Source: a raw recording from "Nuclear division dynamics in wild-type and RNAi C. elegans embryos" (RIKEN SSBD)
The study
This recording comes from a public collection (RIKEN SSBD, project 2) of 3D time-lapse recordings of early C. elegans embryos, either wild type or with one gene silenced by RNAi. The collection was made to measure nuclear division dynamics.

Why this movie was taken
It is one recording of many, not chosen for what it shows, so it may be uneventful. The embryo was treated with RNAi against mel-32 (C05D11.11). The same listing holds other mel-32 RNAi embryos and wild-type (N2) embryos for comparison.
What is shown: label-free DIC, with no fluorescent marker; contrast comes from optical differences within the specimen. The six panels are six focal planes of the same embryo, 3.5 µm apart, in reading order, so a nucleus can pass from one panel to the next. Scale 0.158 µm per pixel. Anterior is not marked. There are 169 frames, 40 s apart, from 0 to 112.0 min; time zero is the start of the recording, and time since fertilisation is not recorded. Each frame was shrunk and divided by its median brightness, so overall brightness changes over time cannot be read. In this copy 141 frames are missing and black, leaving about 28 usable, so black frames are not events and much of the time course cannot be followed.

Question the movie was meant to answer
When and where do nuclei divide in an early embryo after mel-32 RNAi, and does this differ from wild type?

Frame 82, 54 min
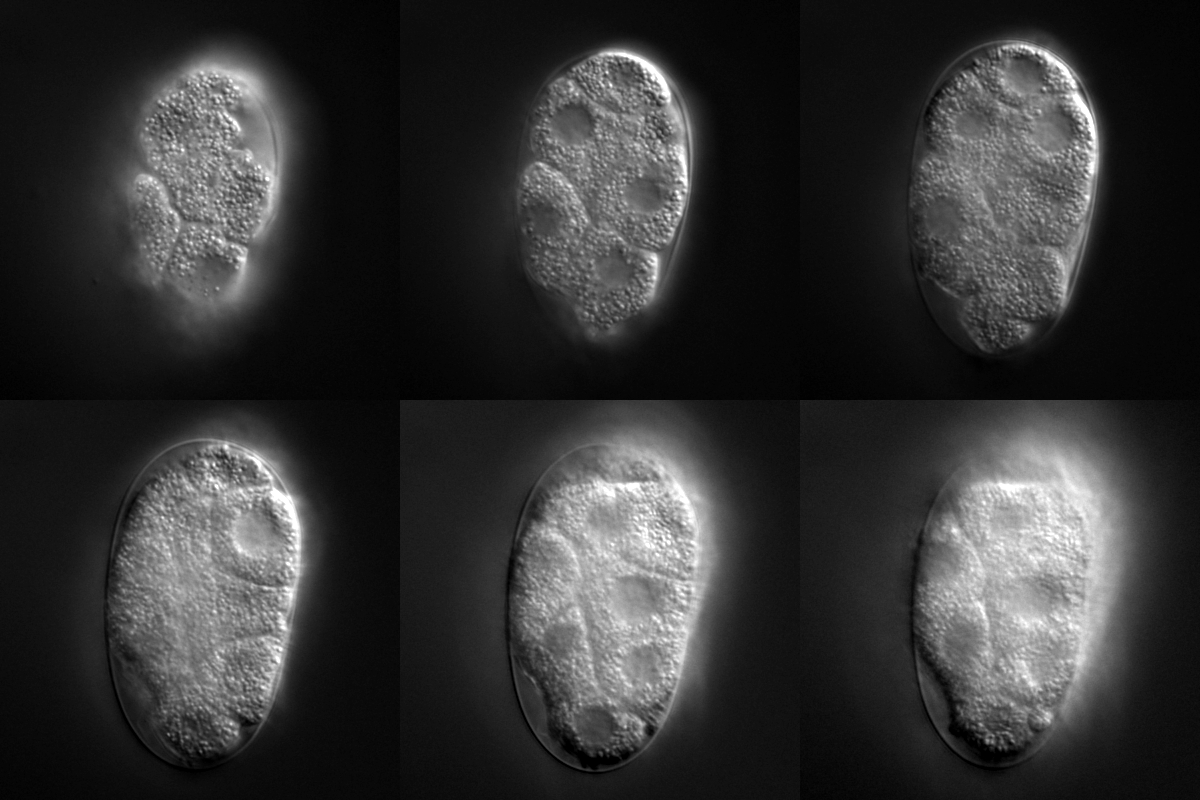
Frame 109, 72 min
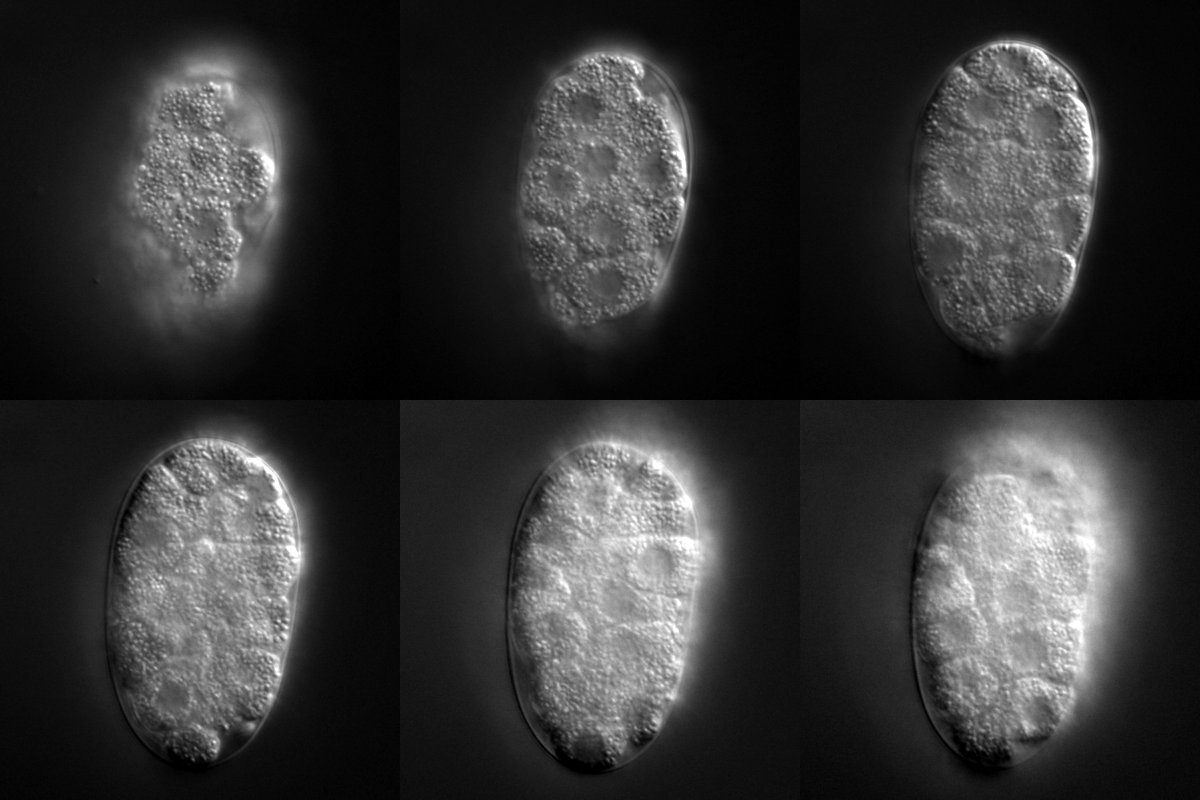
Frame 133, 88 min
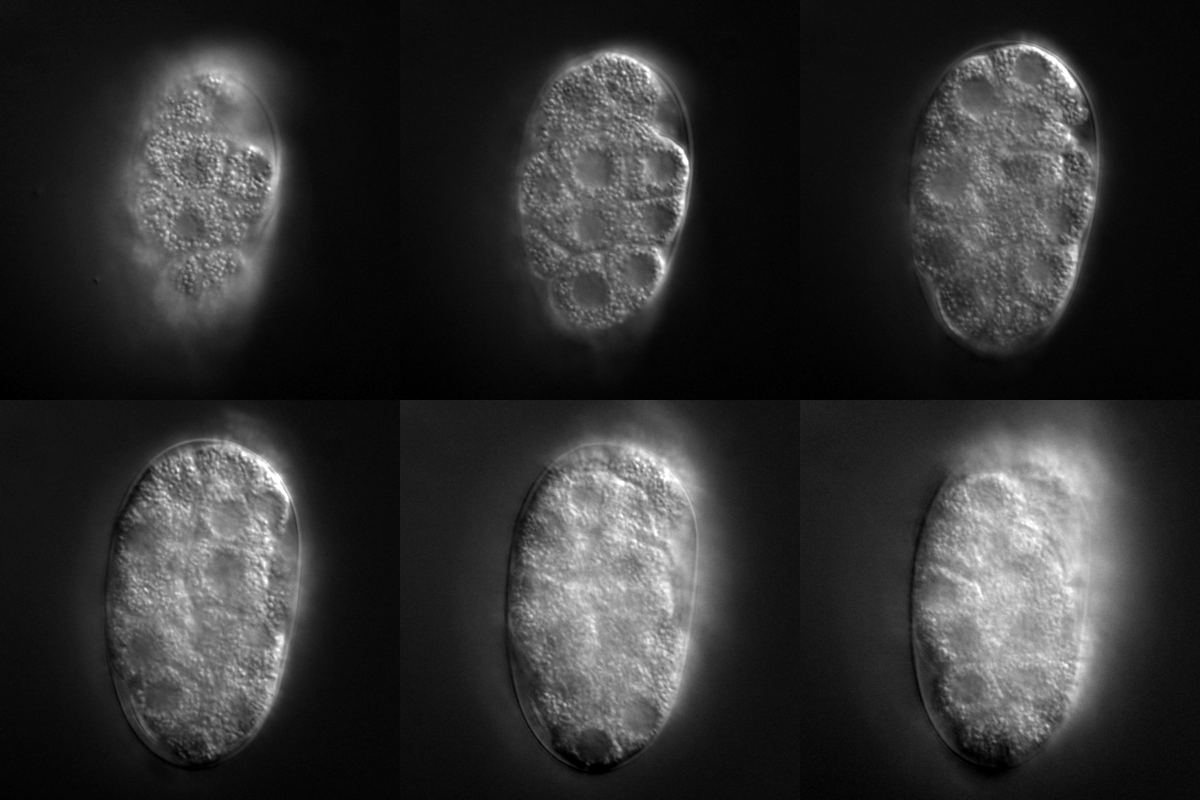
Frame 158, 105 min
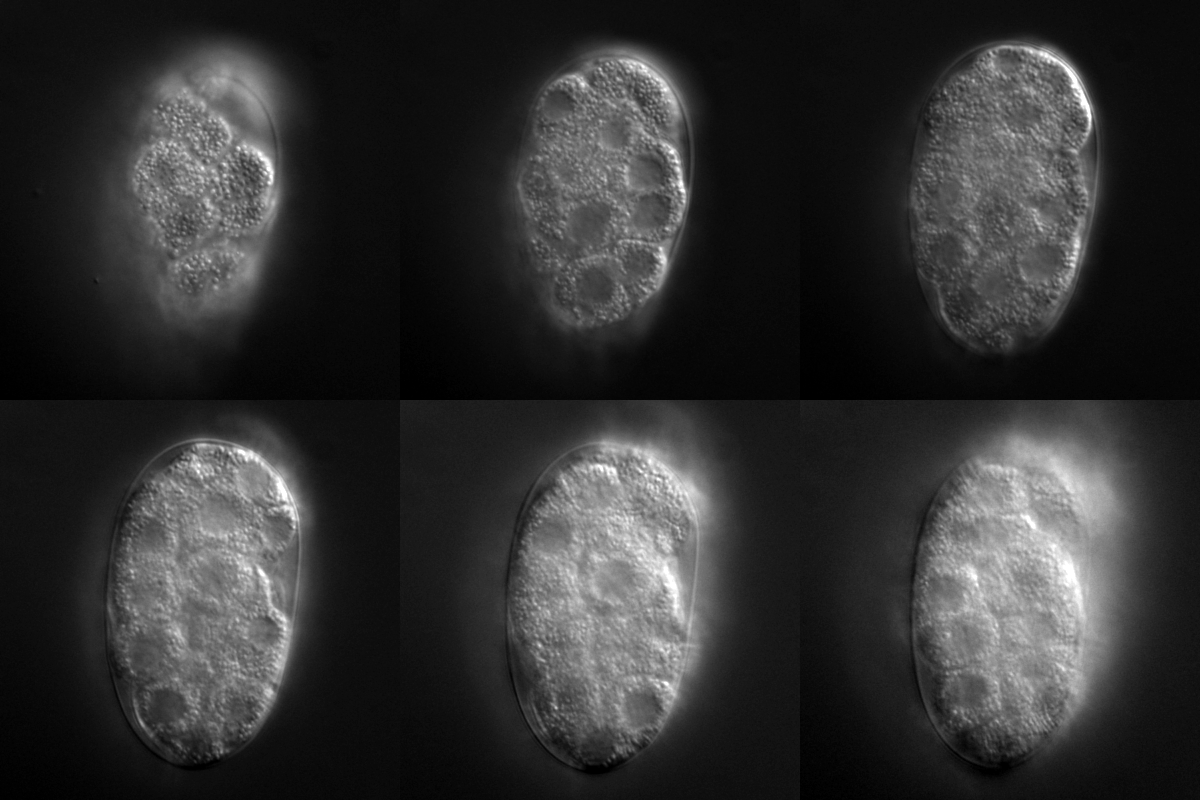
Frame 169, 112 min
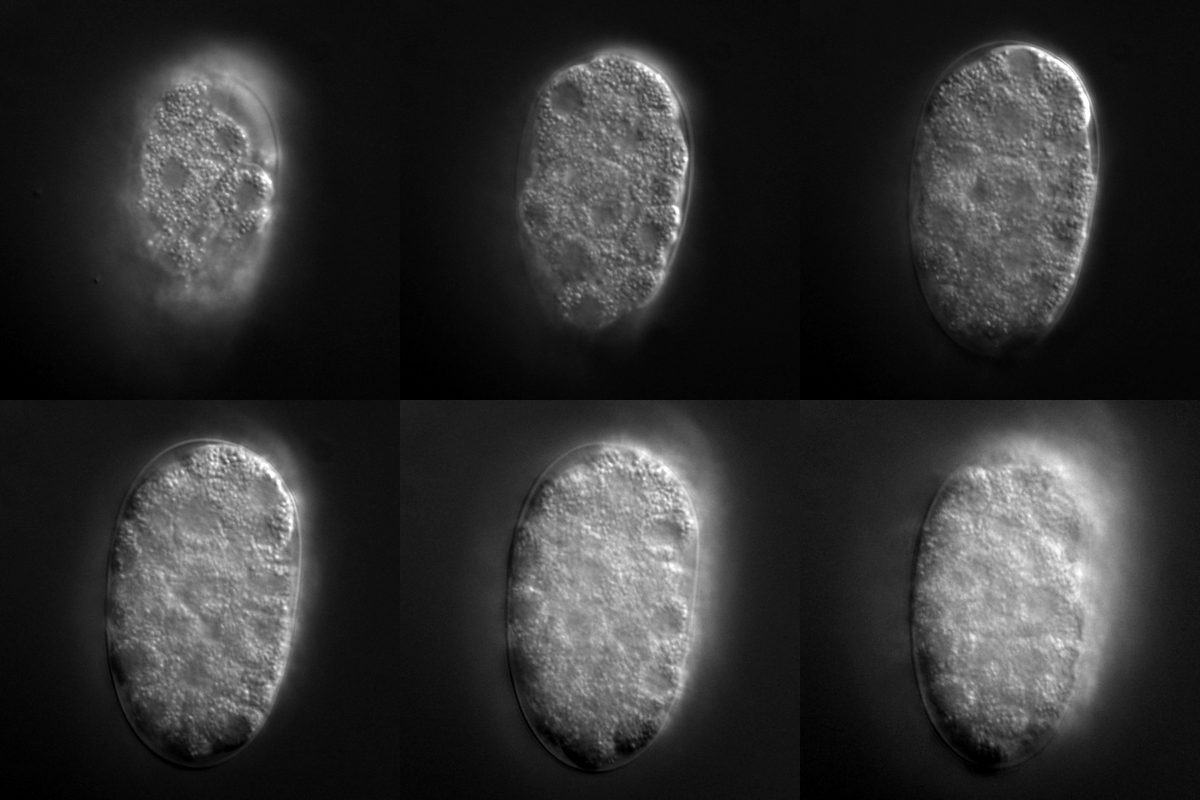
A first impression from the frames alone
A late AB cycle is stretched far more than the early cycles of the same embryo. Frames: similar shallow nuclei keep their arrangement from 72 through 105 min, enlarge and sharpen by 88 min, and lose their outlines only from 100-105 min (shallow middle) to about 110 min (anterior cell). Interphase therefore lasts about 30 to over 36 min. Per my notes, the comparable whole cycle takes about 23-25 min in wild-type recordings of the collection. Early intervals here ran at most a minute or two long (AB furrow 13 vs 12 min; ABa/ABp anaphase 14-15 vs 12-13 min). A cooler stage should slow all cycles by a similar fraction, so it could explain the early lag but not an excess of around half or more later, unless temperature drifted. Inference: a maternal pool of nucleotides or one-carbon units becomes limiting once DNA content has multiplied. A checkpoint, general sickness or light damage are alternatives.

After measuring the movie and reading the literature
Late divisions slow in one mel-32 embryo
In one of three worm embryos with mel-32 silenced, the early divisions ran nearly on time but later ones took roughly 1.2 to 1.6 times as long as in normal embryos; the other two were slow from early on, and the cause was not tested.

What cannot be tested comes first. These movies hold no measure of DNA replication, nucleotide pools or temperature, and the late-only pattern is clear in one of three mel-32 embryos. The cause is therefore open.

mel-32 encodes serine hydroxymethyltransferase, which feeds one-carbon units into nucleotide synthesis (established knowledge). In the main embryo the larger cell at the bottom divides first and P2 is at the top, so anterior is down. Eight AB cells plus MS, E, C and P3 are present at 54 min, so the shallow middle, flank and bottom nuclei at 72 min are the AB16 generation by position and count, without continuous tracing.

In DIC, nuclei are smooth and cytoplasm granular. By a granularity score, four of four clearly scored AB nuclei stay smooth from 72 min until 100-105, 107-109, 107-109 and 110-112 min. Their arrangement is unchanged across the 77-88 min gap. Three of four keep their diameter; the flank nucleus measures smaller.

The same score in three N2 embryos gives AB4 breakdown at 43.5-45.5 min, AB8 at 61-62 min, and AB16 at 84-88 min with one equivocal cell. In the main embryo AB4 is intact at 44.7 min and must break down by about 49. First mitosis to AB4 is thus 1.04-1.15 times normal, while the next two cycles take 51-67 min against 40.5-43, or 1.2-1.6 times. The ranges are separate, narrowly for one cell. Missing frames prevent dividing the excess between AB8 and AB16.

Both other mel-32 embryos are slow, but from early on. Other3 is 1.25-1.30 times normal to AB4 and about 1.3-1.4 in AB8, ranges that touch. Other2 is about 1.2 and then 1.1-1.25, and ends before its AB16 cycle is informative. Slowing repeats in two of two; the clear late excess in none.

The images are single planes without averaging, and N2 had the same processing. A constant cool stage does not explain the main embryo but could explain the siblings. Drifting temperature, a session effect, light damage or general sickness remain possible, because N2 was filmed on other dates without a temperature record.

The nearest paper I opened, PMC5058509, shows that hydroxyurea and UV-C lengthen early interphases, with UV-C delay larger in ABa/ABp than in AB, up to the four-cell stage. What remains new is modest: AB4-AB16 timings after mel-32 RNAi. Restoring the missing frames, interleaving N2 under logged temperature, a PCNA reporter and nucleoside rescue would decide it.

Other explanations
1) One constant cool temperature: predicts one ratio throughout. Against it, main's early and late ranges do not overlap; other2 fits it and other3 is compatible with it. It therefore remains possible for the siblings, about 5% alone for main.
2) Stage temperature drifting down, or a session effect: sibling names share one date (070612) and N2 names carry other dates; no temperature record. Untested, about 20%.
3) Accumulating light damage or unspecific sickness from RNAi: would also grow with time. Untested, about 35%, part of it still a mel-32 effect.
4) Replication checkpoint delay: downstream of nucleotide shortage; untested. P-lineage delays, its known signature at the 2-4-cell stage, were not measured.
5) Misassigned lineage or a hidden division: unlikely (under 7%) given generation count, arrangement and diameters in 3 of 4 cells.
6) Loss of outline from focal drift: unlikely. Cells are lost one after another while neighbours in the same plane stay clear, and daughter-sized nuclei appear at 106-112 min.
7) Data handling: these are single focal planes with no projection or time averaging. Median division and my local contrast scaling alter brightness, not event times, and N2 went through the same processing. The missing 141 frames are the real risk: they set the brackets, and are why two cycles had to be summed; they cannot by themselves create nuclei persisting at 72-100 min or move their loss earlier or later beyond the bracket.

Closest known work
Nearest opened: PMC5058509, replication stress in early C. elegans. SAME: hydroxyurea (nucleotide deprivation) and UV-C lengthen early interphases in DIC; with UV-C the delay index is higher in ABa/ABp than in AB, so delay can grow over a generation. DIFFERS: no mel-32, stops at the 4-cell stage, and AB itself is delayed. LEFT AS NEW: only timings of AB4-AB16 after mel-32 RNAi, in one embryo with a clear late excess.
PMC2265476 (opened by keyword only): early-embryo RNAi phenotype analysis; no match for C05D11.11, mel-32 or slow pace.
Not opened, listing only: PMC4521082, replication and chromosome condensation in embryos; PMC9641140, normal gap-phase introduction.
From memory, untested: a 1998 report that SHMT (mel-32) is maternally essential, and genome-wide DIC RNAi screens that may score slow pace. Not found in the searchable collection.

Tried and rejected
Corrections to my own first version: the N2 nucleus said to last beyond 91 min was a misplaced seed; it lay at or outside the embryo edge, and correctly placed seeds were lost by about 88 min with one equivocal. The AB4 bracket in main was widened to 45-49 min. The rising ratio claimed for other3 is withdrawn after re-timing.
Against the reading: early slowing in both siblings; no rise in other2; flank-cell diameter falls across the gap; the second flank cell too noisy.
Failed measurements: the other5 f120 seed and other4 plane-2 AB4 seed missed nuclei; several fixed seeds in other2 and other3 missed nuclei, so those times rest largely on viewed panels (1-2 min uncertainty). P0 and AB timings in all movies are by eye.
Not possible: separate AB8 and AB16 durations in main; upper cells are mostly P1-derived and were not used.

